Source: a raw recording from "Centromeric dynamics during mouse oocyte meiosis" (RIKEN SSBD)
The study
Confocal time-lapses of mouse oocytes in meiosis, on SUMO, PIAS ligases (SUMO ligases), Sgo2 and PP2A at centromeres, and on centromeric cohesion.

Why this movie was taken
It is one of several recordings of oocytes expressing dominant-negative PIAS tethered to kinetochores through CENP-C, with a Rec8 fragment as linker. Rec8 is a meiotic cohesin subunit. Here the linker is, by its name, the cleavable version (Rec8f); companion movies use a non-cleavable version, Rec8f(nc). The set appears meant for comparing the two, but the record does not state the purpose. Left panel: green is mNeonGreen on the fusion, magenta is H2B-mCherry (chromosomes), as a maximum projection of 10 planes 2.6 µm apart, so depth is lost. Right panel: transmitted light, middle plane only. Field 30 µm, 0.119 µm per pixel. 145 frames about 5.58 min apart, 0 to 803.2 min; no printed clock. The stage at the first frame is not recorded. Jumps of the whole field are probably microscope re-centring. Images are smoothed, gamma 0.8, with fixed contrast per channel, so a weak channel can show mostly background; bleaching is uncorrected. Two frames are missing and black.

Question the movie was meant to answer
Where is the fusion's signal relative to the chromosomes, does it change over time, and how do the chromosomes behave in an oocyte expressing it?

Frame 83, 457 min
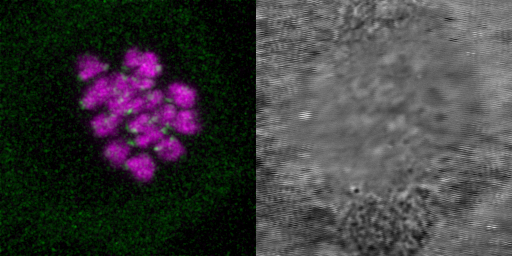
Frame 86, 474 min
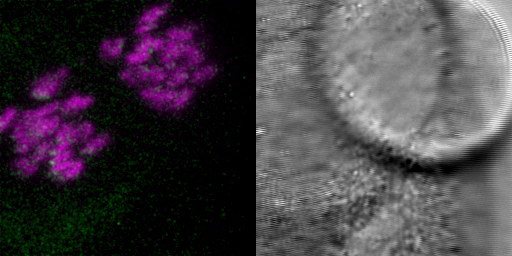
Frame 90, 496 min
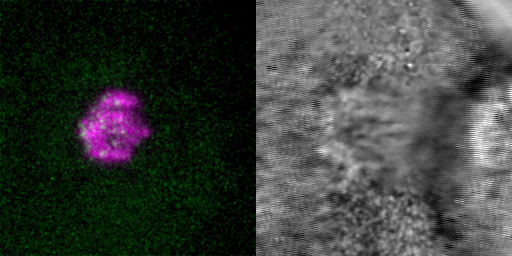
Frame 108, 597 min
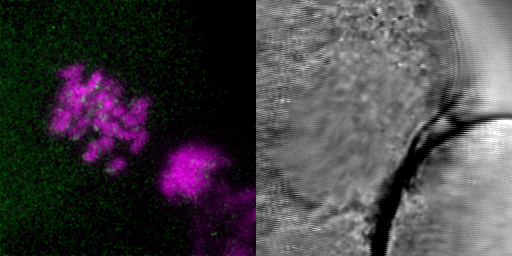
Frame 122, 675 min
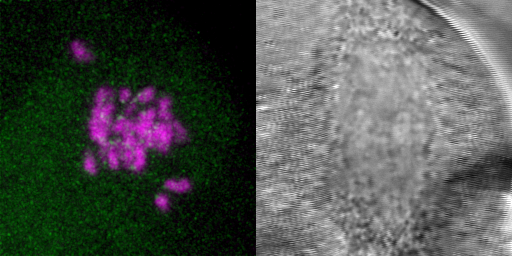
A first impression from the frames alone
Fusion briefly builds up at chromosomes between the divisions, then leaves. Seen and measured in my notes: mNeonGreen relative to H2B roughly doubles by 535-541 min and halves by 552 min as the chromosomes spread. Foci are clear at 524 and 547 min and weak by 591 min. Bleaching cannot produce a rise. Companions with either linker show a pulse, so separase cutting is not needed. Inference: CENP-C binding rises while CDK1 is low, or fresh fusion is loaded. An inhibitor meant to be released would then be reloaded just as meiosis II begins.

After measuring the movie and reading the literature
Tethered SUMO-ligase blocker briefly crowds centromeres between divisions
In 4 of 4 mouse egg cells that could be checked, a fluorescent SUMO-ligase blocker fused to a centromere protein rose about 1.4- to 3.4-fold on the egg's chromosomes after the first division, then fell within about 25 minutes as they spread for the second; why is untested.

The deciding tests for a cause could not be run: no plain CENP-C fusion, SUMO-blind PIAS, inert tag, CDK1 reporter or raw 3D stack is in this set. What follows concerns what is seen.

After anaphase I the egg's chromosomes gather tightly, then spread for meiosis II. In the main movie, green relative to H2B rises from 0.115 to about 0.25 by 525-541 min and returns to 0.13 by 552 min, as the first reader said. The pulse appears in 4 of 4 oocytes whose retained chromosomes stay in view: main and L53 (cleavable), L16 and L20 (non-cleavable). L52 loses its chromosomes, and L31 switches to a small cell, probably the polar body, with only a slow late rise.

Size depends on the baseline. Against late metaphase I the ratio rises about 2.2-fold in main, 2.8 in L16 and 3.1-3.4 in L20, but only 1.4 in L53. Individual foci gain less than the total, and in L53 they merely return to metaphase brightness after dimming in anaphase. Green between foci rises as well. So "more fusion on the chromosomes" is firmer than "brighter centromeres".

Could the projection make it? In part. These are smoothed maximum projections with coarse planes; foci overlap when chromosomes are compact, and H2B rises too in 3 of 4 oocytes. But in L16 green falls 60% while H2B is steady, and polar-body chromatin with equally bright H2B shows little green. Bleaching cannot make a rise. I put a pure artefact at about 15%.

The reader's interpretation holds on two points: bleaching is not the cause, and separase cutting is not needed (2 of 2 non-cleavable oocytes). Its preferred cause, CENP-C binding when CDK1 is low, is not supported: in chicken cells CDK1 promotes CENP-C binding to CENP-A nucleosomes (PMC8942963). New synthesis alone does not explain the abrupt loss. "Reloaded just as meiosis II begins" is better put as accumulating between the divisions and leaving as chromosomes spread.

PIAS-driven recruitment to SUMO-rich centromeres is my leading guess, about 40%. It rests on the title of the likely source paper and an unread abstract recalled from memory. That paper may already show the pulse.

What remains new against papers I opened is the time-course itself, for this construct in these four oocytes. It is repeatable; its cause, generality and novelty are open.

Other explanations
1. CENP-C half binds more while CDK1 is low (about 20%). For: timing, and independence of linker. Against: in chicken DT40 cells CDK1 phosphorylation helps CENP-C bind CENP-A nucleosomes. CENP-C is more mobile in interphase, which could let bleached fusion be replaced but does not explain the later loss. Test: plain mNeonGreen-CENP-C with a CDK1 reporter; cannot be run here.
2. Loading of newly made fusion (about 15%). For: cytoplasmic green later climbs to about 20, and the probable polar body in L31 lacks a sharp pulse. Against: it does not explain the sharp fall. Test: translation block; cannot be run here.
3. General stickiness of telophase chromatin (about 10%). For: between-foci green rises, and L53 foci do not exceed metaphase I. Test: inert chromatin tag; none available.
4. Artefact of projection, depth, compaction or bleed-through (about 15%). For: H2B also rises in 3 of 4; max projections only. Against: L16 with steady H2B, polar-body bleed-through bound, foci visible by eye.
5. Separase cutting and re-binding: not required, since 2 of 2 non-cleavable oocytes show the pulse. A linker effect on size cannot be judged (2 and 2).

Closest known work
Nearest opened: PMC8942963 (passages read). Same: CENP-C behaviour depends on cell-cycle stage. Differs: chicken somatic cells, mobility rather than amount, no PIAS, no meiosis; it argues against the reader's CDK1 inference. Left as new against it: the timed rise and fall of a CENP-C-tethered PIAS on mouse oocyte chromosomes between the divisions.
PMC9194678 (passages read): SUMO and PML gather around chromosomes in maturing mouse oocytes; no such time-course in the passages returned.
PMC10172491 (passages read): inner-centromere proteins including CENP-C are SUMO-modified, and excess SUMO removes them; no oocyte time-course in the passages returned.
PMC2652116 (abstract opening only): some centromere proteins are absent at anaphase/telophase I and later reload in male mouse meiosis; opposite timing.
PMC10721191 (abstract opening only): dynamic prophase CENP-C in Drosophila oocytes; other stage.
Ding et al. 2018 (not opened, no PMC copy found): likely source and the closest of all; could remove the novelty.

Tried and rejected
Rejected as sole cause: bleaching, saturation, bleed-through, and compaction/depth. Depth or projection may still contribute, since H2B rises in 3 of 4. L31 as a replicate: follows a small cell, probably the polar body, from about frame 59. L52: chromosomes out of view. Finer focus-versus-diffuse split: completed for L53 only; it returned nothing or stopped early for main, L16 and L20. A cleavable versus non-cleavable size difference is not claimed (2 and 2).

